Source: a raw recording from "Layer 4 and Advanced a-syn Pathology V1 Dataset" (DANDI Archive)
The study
Alpha-synuclein preformed fibrils, which seed Lewy-like aggregates, were injected into mouse primary visual cortex (V1), and neuronal calcium was imaged there in vivo, in layer 4 at 3-6 months after injection and, in another mouse line, at an advanced stage of pathology.

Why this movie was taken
It is one of many raw recordings made to follow V1 activity, not chosen for what it shows. Live Scnn1a-Cre:GCaMP8s mouse 1270, 6 months after injection; the file does not say whether it got fibrils or was a control. The run is labelled DG, read as drifting gratings; stimulus times are not stored. Two-photon imaging of GCaMP8s, mainly in layer 4 excitatory neurons: brighter when they fire; it does not label aggregates. Left: fluorescence. Right: dF/F in the same field, against each pixel's 30th percentile in this clip, black 0% to white +59%; fine speckle is noise, embossed edges are tissue motion. The clip is 150 frames over 59.6 s (0.4 s apart), an excerpt (raw frames 617-1216 of 1500 at 10 Hz), 4 raw frames averaged into each, rigidly aligned and smoothed; brief events are blurred. Scale unknown; the picture may be rotated or mirrored.

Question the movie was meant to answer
Which labelled cells, if any, change in calcium signal during the run, when, where, and are any changes shared between cells?

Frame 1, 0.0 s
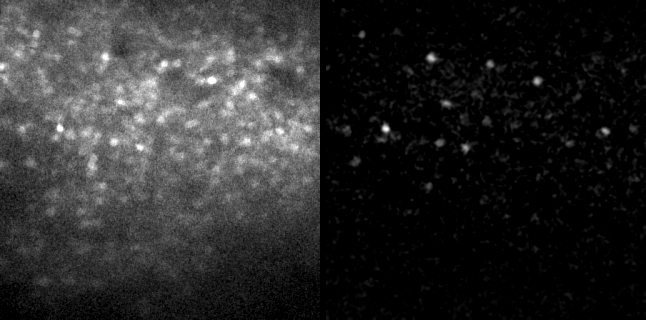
The labelled cells are mainly layer 4 excitatory neurons of primary visual cortex, which receive visual input from the thalamus and pass it to other cortical layers. When such a neuron fires, calcium enters through voltage-gated channels and GCaMP8s brightens, then fades as calcium is cleared, so each soma reports its own recent spiking. Visual drive normally recruits only part of this population at a time, because cells differ in their preferred orientation and receptive field. In fibril-injected animals, seeded alpha-synuclein aggregates could disturb synapses and excitability, but this mouse's treatment is unknown and aggregates are not visible.

At this moment activity is sparse: roughly a dozen scattered somata stand above their own baselines, a few strongly, while most of the many labelled neurons stay near theirs. The strongest lies at one side of the dense cell band; others, including three clear ones in the close-up, are separated by quiet cells, so the active cells do not form a compact cluster. Some were probably already firing when the excerpt began, and their shared elevation could reflect a grating, arousal or coincidence. Dark gaps among the cells are probably blood vessels. Signal is weak in the dim region beyond the band, so silence there says little.

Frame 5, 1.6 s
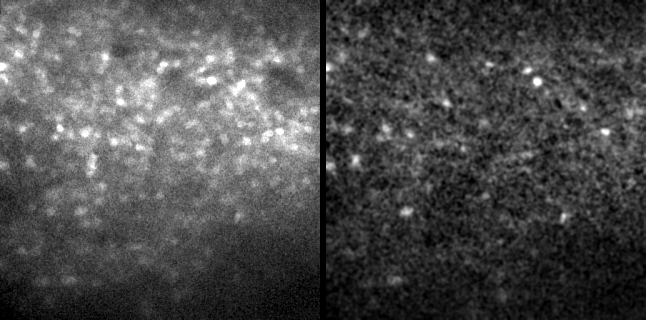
The layer 4 population widens from a few early-active cells to a larger scattered set, over a diffuse rise in GCaMP8s signal. The strongest soma at the start dims by about a third within a second but does not switch off, so it probably slows its firing rather than stopping; several other early cells also dim. At 1.2 s, a neuron beside a persistently active soma brightens, as does another on the same side of the band; the persistent soma itself strengthens. By 1.6 s, other separated somata have joined, including two near the band's dim margin. One cell in the dim region had already risen faintly by 0.8 s, so events are detectable there.

The diffuse signal climbs first on the vessel-shadow side of the dense band, then across the whole field, reaching about 15% above baseline. It probably reflects shared activity in labelled dendrites and axons, driven by a grating or arousal. However, paired dark and bright edges suggest slight tissue movement, so focus could contribute to the diffuse rise and to some apparent recruitment.

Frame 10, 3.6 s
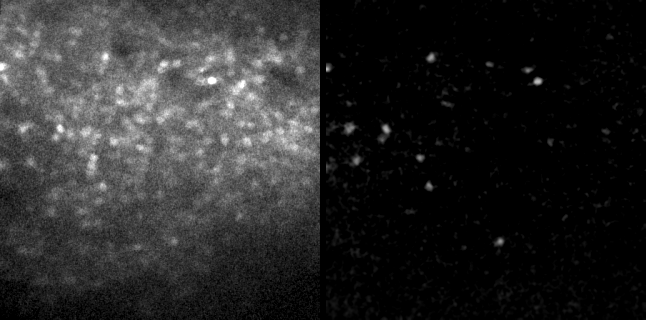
The layer 4 neurons keep taking turns: new cells fire while the diffuse signal subsides. One soma below the dense band brightens sharply at 2.0 s, and its near neighbour by 2.4 s; both decline by 3.6 s, suggesting spike bursts followed by calcium clearance. The persistent soma stays strong, while its partner peaks around 2.0–2.4 s and weakens. Several cells active at 1.6 s, including one far along the band, fade by 3.2 s, as a soma in the dim region emerges from 2.8 s. These staggered times suggest differently tuned or independently driven cells, but two neighbours firing in order do not establish a travelling wave.

At 3.6 s almost the whole field drops by about 11% within one frame, dim tissue in the same proportion as bright. A loss of stray light or a detector offset would take the same amount everywhere, so neither fits. GCaMP8s can halve in about 0.2 s (fly visual neurons, PMC10060165), so shared neuropil input ending could do this. Vessel shadows fall as much as tissue, though, so a change in laser brightness or out-of-focus light is also possible. Active somata still exceed their surroundings.

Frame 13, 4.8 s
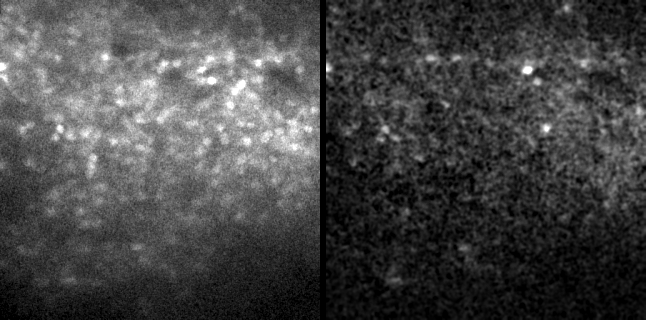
Activity passes between two adjacent layer 4 neurons as a broader rise in GCaMP8s signal returns. The persistent soma holds through 4.0 s and then fades, while its partner, weak at 3.6 s, brightens sharply by 4.4 s and is the strongest cell at 4.8 s. It is probably firing a second burst after its earlier peak. Their opposite courses argue against one focus shift driving both, and suggest different tuning or inputs; they do not show that one inhibits the other. A quiet soma deeper in the band joins abruptly at 4.8 s, while the dim-region cell and several far along the band decay.

The diffuse signal climbs over about a second, most in the cell-dense tissue on the vessel-shadow side and least in the dimmest tissue. This uneven pattern fits shared neuropil activity better than a detector offset. The vessel shadows brighten nearly as much as the tissue around them, however, so out-of-focus signal or a brightness change contributes, and some cells look stretched, so movement may too.

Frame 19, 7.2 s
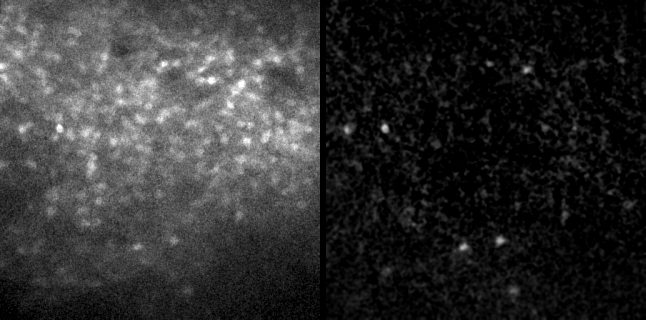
The layer 4 population again hands activity to different, separated cells while the shared GCaMP8s signal subsides. The neuron that led the adjacent pair fades gradually over about 2.4 s and stays above baseline, probably because some spiking continues while calcium is cleared. Its neighbour fades with it, so their earlier opposite courses were not a fixed alternation. The cell that joined abruptly deeper in the band is much weaker by 5.6 s, which fits a brief burst.

Far along the band, the soma that was strongest when the clip began strengthens again by 5.6 s and holds to 7.2 s, so it has been active almost throughout; a weaker nearby soma is elevated too. In the dim region, one neuron peaks around 5.2–5.6 s, weakens, then rises again at 6.8 s as a second appears and a third brightens faintly. This could be shared drive, although a focus shift could also reveal them together.

The diffuse signal wanes over about 2 s and is almost back to baseline at 7.2 s. Unlike the one-frame drop at 3.6 s, this slower decline fits neuropil input fading as well as an imaging change does.

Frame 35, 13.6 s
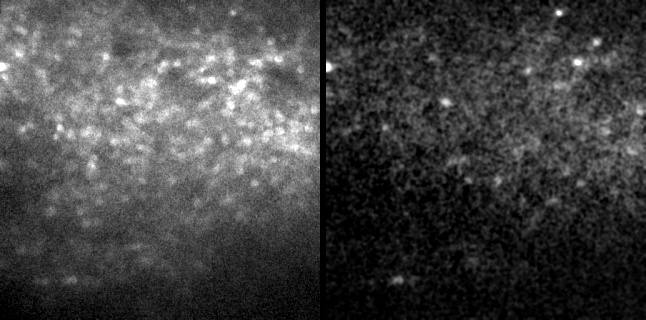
The layer 4 population passes through a quiet spell, then recruits a new scattered set of neurons as the shared GCaMP8s signal returns. By 8.4 s both dim-region cells active at 7.2 s have nearly faded and few somata stand out, so firing is probably sparse rather than absent. At 10.0 s a soma at the margin beyond the band, opposite the dim region, brightens strongly along with another deep in the dim region. Both weaken at 11.6 s, when the whole field falls by 12% in one frame, and return by 12.4 s. They may share drive, but such distant cells coming and going with the field could also reflect a brightness or focus change.

Two neighbouring neurons beside a vessel shadow emerge by 12.4 s and persist, and a mid-band soma and one at the field edge join by 12.8 s. The diffuse signal recovers first on the vessel side, then through the cell-dense tissue while staying weak in the dim region. That pattern favours neuropil activity over a uniform offset. The lows so far, near 3.8, 8.0 and 11.6 s, are about 4 s apart, which hints that repeated gratings pace the shared signal.

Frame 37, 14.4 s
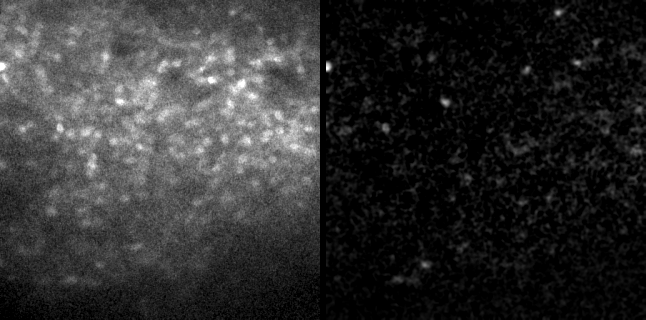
The layer 4 population loses its shared GCaMP8s elevation while individual neurons keep separate time courses. At 14.0 s the diffuse signal is still up and now reaches faintly into the dim region; by 14.4 s it has collapsed field-wide in one frame. Earlier one-frame drops came at 3.6 and 11.6 s, with a slower fall to a low at 8.0 s. Shared lows are thus arriving roughly every 4 s, this one a little early. That hints at repeated gratings, though without stimulus times this is a guess. The fall is much larger in bright tissue than in dim, so it is not stray light or a detector offset; input ending or a brightness change could produce it.

Of the two neurons beside the vessel shadow, one is already fading at 14.0 s and the other follows by 14.4 s, while a nearby soma peaks at 14.0 s. The mid-band and field-edge somata stay active, and another band cell stands out more clearly at 14.4 s. In the dim region, one cell fades as its neighbour appears despite the drop, probably fresh firing, though a focus shift could swap them.

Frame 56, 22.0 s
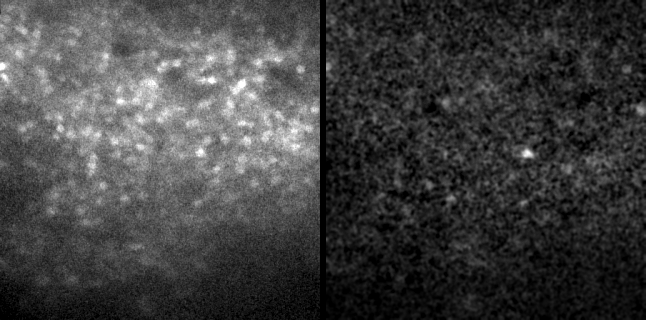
One layer 4 neuron in the lower part of the dense band starts a sustained active period while most others fire briefly or stay near baseline. It emerges by 16.8 s, is very bright at 18.4 s and still stands out at 22.0 s. GCaMP8s decays much faster than that, so the cell is probably firing repeatedly. It also stays bright through a deep field-wide drop at 19.6 s, so the shared signal alone cannot explain it.

At 18.0 s a second soma in the band and one at the field edge brighten abruptly, but both have faded sharply by 19.6 s; the edge cell partly returns by 21.6 s. Their coincidence with the high diffuse signal suggests shared drive, though focus could contribute.

The deepest shared lows fall at 15.2 and 19.6 s, 4.4 s apart, close to the roughly 4 s spacing seen earlier. A briefer dip at 21.6 s, before the rise at 22.0 s, shows that irregular fluctuations are added to any such rhythm. From about 20.4 s the mid-band soma has a dark spot beside it, so some of its signal is then probably tissue displacement.

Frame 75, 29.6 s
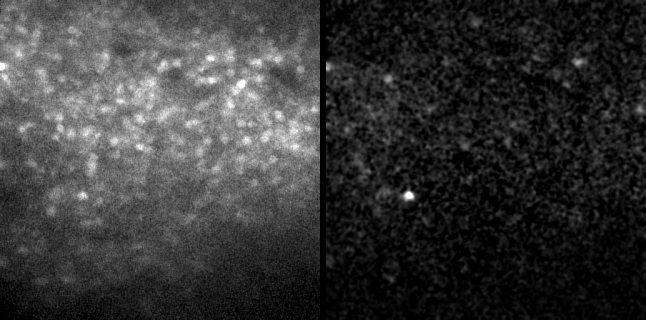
The layer 4 population hands activity from the sustained neuron to a new scattered set. That neuron fades through 23.2 s and is barely above baseline by 24.4 s, so its spiking has probably stopped and calcium is clearing. A soma at the lower margin of the band brightens at 24.0 s and still stands out as the field drops deeply at 24.4 s.

Two neighbouring neurons beside a vessel shadow brighten strongly by 25.2 s, one already visible at 24.8 s while the field is still low, so the first probably has its own drive. The shared GCaMP8s signal follows, peaking near 25.6 s. Both cells then dim but remain visible through the low field at 27.2 and 28.4 s. A neuron on the opposite side of the band is elevated from 25.6 to 29.6 s, strongest at 26.4 s, so continued firing is likely. By 29.6 s another lower-margin neuron has become strongest, near but distinct from the one at 24.4 s.

At 28.4 s the diffuse signal is higher on that opposite side and low around the pair. A uniform detector offset cannot produce this; regional neuropil activity or uneven focus could.

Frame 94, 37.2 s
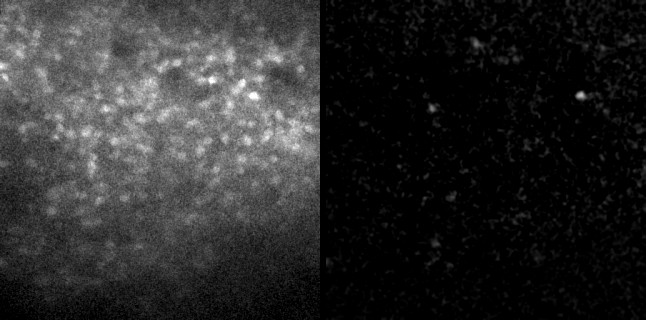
The layer 4 population falls into a long quiet spell while activity passes from the lower-margin neuron to a mid-band neuron, then to one near a vessel shadow. The lower-margin cell weakens by 30.8 s and is barely visible at 32.0 s, as expected if its burst ends and calcium is cleared. From 31.2 to 33.2 s the whole field stays below baseline, the longest shared low so far. The mid-band soma emerges faintly within it at 32.0 s, is clear by 33.6 s and stays elevated through 37.2 s. This outlasts GCaMP8s decay after a single burst, so it is probably spiking repeatedly.

The shared signal jumps at 34.0 s, collapses to a deep low at 35.6 s and recovers modestly across the whole field at 36.0 s, when the neuron near the shadow appears. By 37.2 s the diffuse signal has fallen but this soma is brighter, so its own firing probably drives it. A dim-region cell flares at 36.4 s, when the diffuse signal is higher on that side than in the band. The deep lows at 31.6 and 35.6 s are again 4 s apart, which fits drive paced by repeated gratings on top of irregular fluctuations.

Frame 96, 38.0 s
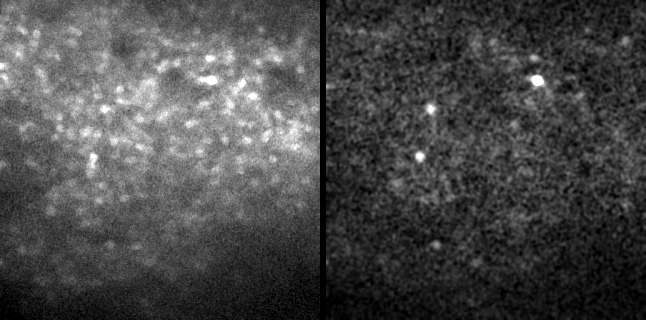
Several separated layer 4 neurons are recruited within 0.8 s as the shared GCaMP8s signal returns, while the neuron that had just brightened near the vessel shadow falls back. That cell is still bright at 37.6 s but loses more than half its elevation by 38.0 s, even though its surroundings are rising. Its firing has therefore probably paused, and GCaMP8s is fast enough to show the calcium being cleared.

At 37.6 s the soma that was persistently active at the start of the clip, beside a vessel shadow, becomes the strongest cell again, and the faintly elevated mid-band neuron brightens sharply; both hold through 38.0 s. A third soma, near the band's lower margin, joins strongly only at 38.0 s, when the weaker partner beside the strongest and one in the dim region also become clearer. These near-coincident onsets suggest shared drive, perhaps a grating or arousal, with each neuron's tuning setting whether and when it responds.

The diffuse signal rises first on the vessel side, then reaches the lower tissue. That order fits neuropil recruitment, though a focus shift could contribute.

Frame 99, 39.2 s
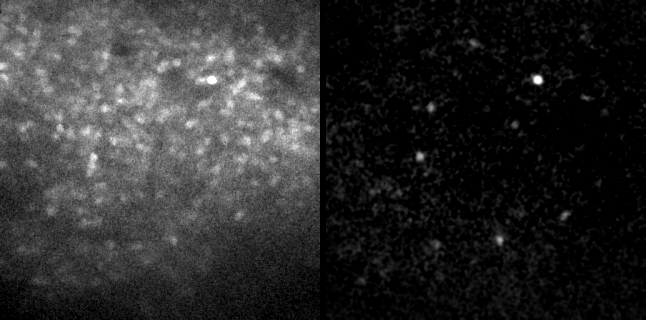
The layer 4 neurons recruited almost together now fall out of step as the shared GCaMP8s signal collapses. The mid-band soma dims from 38.4 s and the lower-margin one from 38.8 s, probably as their bursts end and calcium is cleared. The strongest soma, beside the vessel shadow, stays bright through 39.2 s, so it is probably still spiking. A common input could have started all three, but their tuning or other inputs seem to set how long each responds.

Against the falling background, two separated neurons toward and within the dim region become clear at 38.8 s and persist. Fresh firing is likely, although a focus shift could reveal both at once.

The diffuse signal falls over about 0.8 s, first and most in the dense band, while the dim side keeps a slight elevation. A uniform offset should depress dF/F most where baseline is dim, so waning neuropil activity or uneven focus fits this drop better.

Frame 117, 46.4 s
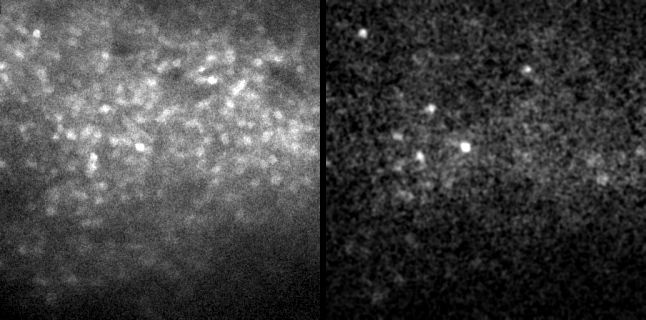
The layer 4 neuron beside the vessel shadow ends a long active period, and by 46.4 s another scattered set takes over. It has been bright since 37.6 s and stays so to about 43 s, implying more than 5 s of repeated spiking. It then weakens stepwise, partly recovers with the field at 45.6–46.0 s, and fades as its adjacent partner stands out at 46.4 s. This is the same pair that swapped activity at 3.6–4.8 s.

A neuron on the opposite side of the band peaks at 41.2 and again at 44.0 s. The second peak falls during a deep low in the shared GCaMP8s signal, so its own firing probably drives it. A nearby cell brightens at 45.2 s after this one has weakened, again suggesting separate inputs. The dim-region neuron clear at 39.2 s is gone by 40.4 s, so its activity was brief.

The shared signal has deep lows at 39.6 and 44.0–44.8 s, again spaced by roughly 4 s. Between them it returns at 41.2 s and shifts toward the lower tissue at 42.8 s. When it rises again at 45.6 s, a mid-band soma and one at the far edge start to brighten, sharply by 46.0 s. Shared drive, perhaps a grating, could recruit both, but the changing regional pattern leaves room for focus shifts.

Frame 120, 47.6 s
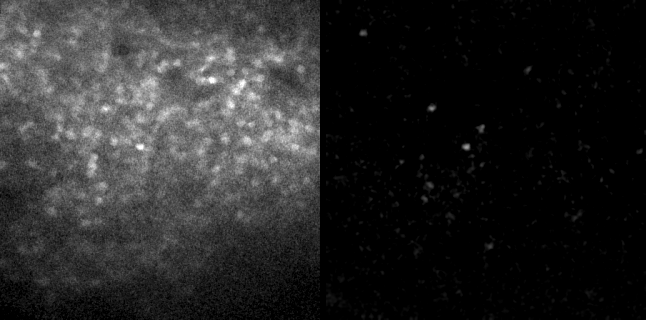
The layer 4 neurons recruited together at 46.4 s lose their shared elevation over the next 1.2 s, but they do not fade in step. The mid-band soma and the one at the far edge weaken at each step, and a neuron lower in the band nearly disappears by 47.6 s, probably as bursts end and calcium is cleared. Another band neuron barely dims at 46.8 s while its surroundings fall, so it probably keeps spiking a little longer.

Near the mid-band soma, a second neuron emerges at 47.2 s and persists through the low at 47.6 s, which favours its own late firing. A lower-margin neuron also appears at 47.2 s but fades within 0.4 s.

The diffuse GCaMP8s signal declines progressively, consistent with neuropil input ending. However, vessel shadows become more distinct as it falls, so a focus shift may contribute to the decline and to the newly revealed cells.

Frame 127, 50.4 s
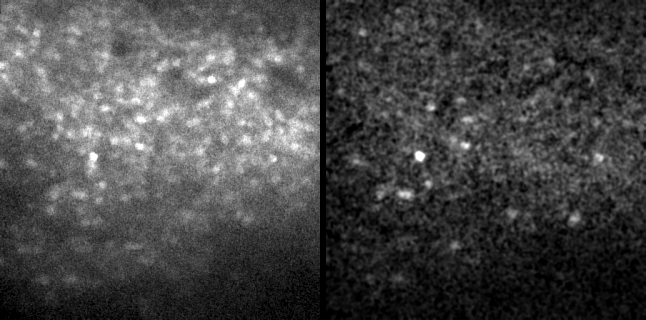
The layer 4 population passes through a brief quiet spell, then recruits a broader, scattered set of neurons as the shared GCaMP8s signal returns. At the 48.4 s low, two band neurons remain faintly above baseline; both then rebrighten, so they probably resume stronger firing. A neuron at the band's lower margin emerges at 48.8 s, before most of the diffuse rise, and peaks at 49.2 s. Its immediate neighbour, the cell that led at 29.6 s, then joins and is as bright or brighter by 50.0 s, when several mid-band cells also appear. Touching cells that start a second apart probably receive different inputs.

By 50.4 s, one soma above them has gone from weak to the strongest cell in 0.4 s, while its surroundings rise only modestly. It is the lower-margin cell recruited at 38.0 s, and this fits a vigorous spike burst. Others appear farther along the band and toward the dim region.

The alignment shifts by about half a pixel at 50.0–50.4 s and some somata look stretched, so the tissue moved as recruitment widened. The mouse may have moved, and arousal or locomotion can raise V1 activity, but displacement could also have revealed the fainter cells; a grating remains possible.

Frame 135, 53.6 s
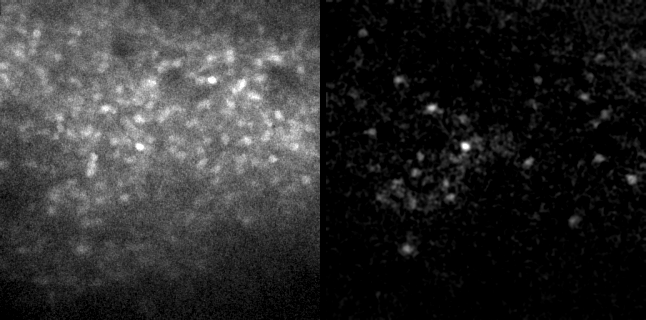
Strong activity passes from one layer 4 neuron to another, and a scattered set of cells stays active as the shared GCaMP8s signal collapses. The strongest soma at 50.4 s remains bright through 52.8 s, so what I called a burst was the start of more than 2 s of probably repeated spiking. It weakens at 53.2 s and more than halves by 53.6 s, as expected when firing stops and calcium is cleared.

A mid-band neuron that had dimmed after 50.4 s recovers from 52.4 s and is the strongest by 52.8–53.2 s, joined by separated neurons in the band, at its margins and in the dim region. Many persist through the field-wide low at 53.6 s, which favours their own firing over diffuse contamination. Shared drive could explain the grouped recruitment, but the mid-band soma looks smeared at 52.4 s, so tissue movement may have helped reveal some cells.

At 51.2–51.6 s the diffuse signal is lopsided, much higher on the first neuron's side and in the lower tissue there, which argues against a uniform offset; regional neuropil activity or uneven focus could produce it.

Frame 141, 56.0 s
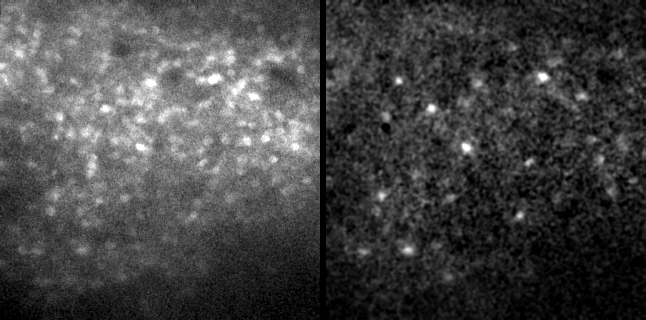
Layer 4 neurons keep individual time courses through the field-wide low, then a new set joins as the shared GCaMP8s signal returns. The mid-band soma fades stepwise until 55.6 s, probably as firing wanes and calcium is cleared. Meanwhile three separated neurons, two farther along the band and one beside a vessel shadow, strengthen at 54.0–54.4 s while the field is darkest, so their own spiking probably drives them. A dim-region neuron also persists throughout.

At 54.8 s the diffuse signal returns by about 10% in one frame, and a lower-margin soma appears abruptly. A band neuron above it peaks later, at 55.2–55.6 s, and both weaken by 56.0 s. Shared drive with different tuning could explain this, but so sudden a field-wide step may be partly optical.

At 56.0 s the mid-band soma rebrightens sharply, probably a fresh burst, as a cell beside a vessel shadow joins. The latter abuts a constantly bright soma, and a paired bright and dark spot elsewhere indicates tissue movement, so displacement may inflate its rise.

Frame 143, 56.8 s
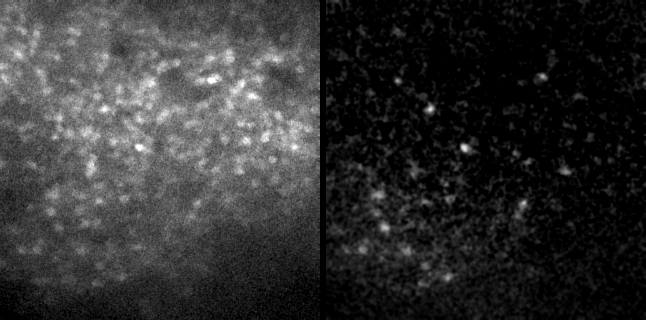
The layer 4 population loses its shared GCaMP8s elevation over 0.8 s, while a few neurons keep firing and others toward the dim region become active. The mid-band soma dims only modestly after its fresh rise, and a second band neuron on the side away from the vessel-adjacent cell also stays bright through the low, so both are probably still spiking or clearing a strong burst. The cell beside the vessel shadow remains bright at 56.4 s, after the displacement spot has gone, then fades; this makes real firing more likely than I suggested.

A neuron at the lower margin appears abruptly at 56.4 s and weakens. Nearby, one soma dims as its adjacent neighbour emerges, probably a handoff between two cells. In the dim region, one cell fades while two others strengthen.

The diffuse signal collapses in the dense band but lingers on the side with those newly active cells, much as at 39.2 s. Regional neuropil activity could do this, but sharper vessel shadows and cells suggest a focus tilt may contribute.

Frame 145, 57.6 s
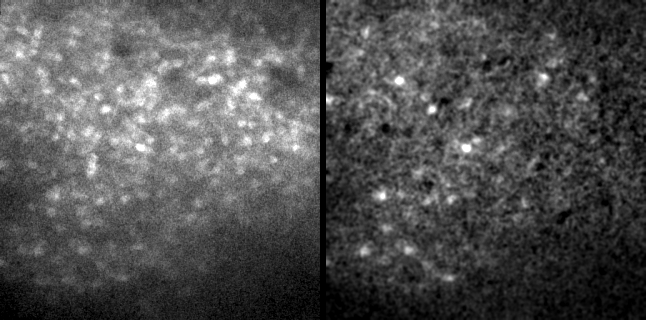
A layer 4 neuron that was strong at 54.0–56.0 s fires again as the shared GCaMP8s signal moves back into the dense band. This cell, farther along the band from the two sustained neurons, had dropped back by 56.4 s, is faint at 56.8 s, bright at 57.2 s and among the strongest by 57.6 s. It climbs before most of the diffuse rise, so its own spiking probably drives this second burst, about 3 s after the first began.

The mid-band soma and its band companion stay high throughout and brighten with the field at 57.6 s, which favours continued firing. A dark spot beside the companion indicates tissue displacement, so part of its last rise is uncertain. Meanwhile the handoff cell near the lower margin has nearly faded by 57.2 s, and one dim-region neuron wanes stepwise, probably as calcium is cleared.

Two other dim-region cells and a soma below the band dip at 57.2 s and return together. Shared drive could do this, but so could a focus tilt, since the diffuse signal drops on that side as the band rises.

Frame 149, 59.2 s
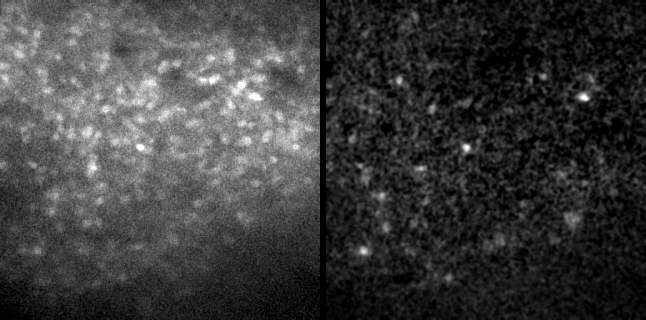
The layer 4 population winds down a sustained set of neurons as the shared GCaMP8s signal more than halves from its peak at 58.0 s, the highest of the clip, and one cell fires afresh. The mid-band soma outlasts its two band companions, which fade stepwise after 58.4 s, probably as spiking wanes and calcium is cleared. The companion beside the displacement spot stays bright at 58.4 s after that spot has gone, so its firing now looks more secure.

At 58.0 s the soma below the band and a dim-region cell brighten together, with several weaker neighbours appearing for one frame. Shared drive or a brief focus change could explain this. The below-band soma then fades, while the dim-region cell persists to 59.2 s.

The neuron beside a vessel shadow, modestly elevated at 58.8 s, becomes the strongest by 59.2 s while the field around it hardly changes, so its own spiking probably drives it. The same cell was active at 54.0–54.8 s, so it is probably reused rather than new.

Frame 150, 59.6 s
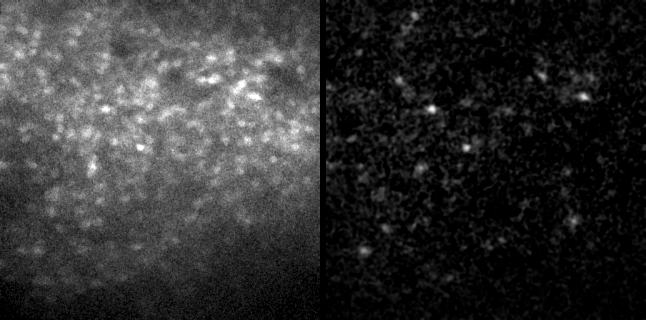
One layer 4 neuron in the dense band fires strongly as most of the other active cells fade and the shared GCaMP8s signal falls further. It is the mid-band soma's companion, which had faded by 59.2 s and is the strongest cell 0.4 s later. It rises while its surroundings darken, so its own spiking probably drives the change.

The neuron beside the vessel shadow is already weaker than at 59.2 s, suggesting a brief burst followed by calcium clearance. The mid-band soma and the persistent dim-region cell also dim but stay above baseline, while a lower-margin soma nearly disappears. A small group near the field edge on the vessel side becomes clearer.

The diffuse loss includes the dim side. It comes near 60 s, where a shared low recurring about every 4 s is due, so the end of shared visual input is a likely cause, although a brightness or focus change is not excluded. The clip ends mid-handoff: individual cells keep separate time courses. The 4 s rhythm suggests that gratings pace part of the shared signal, but which cells prefer which grating, and any effect of fibrils, cannot be determined from this recording.

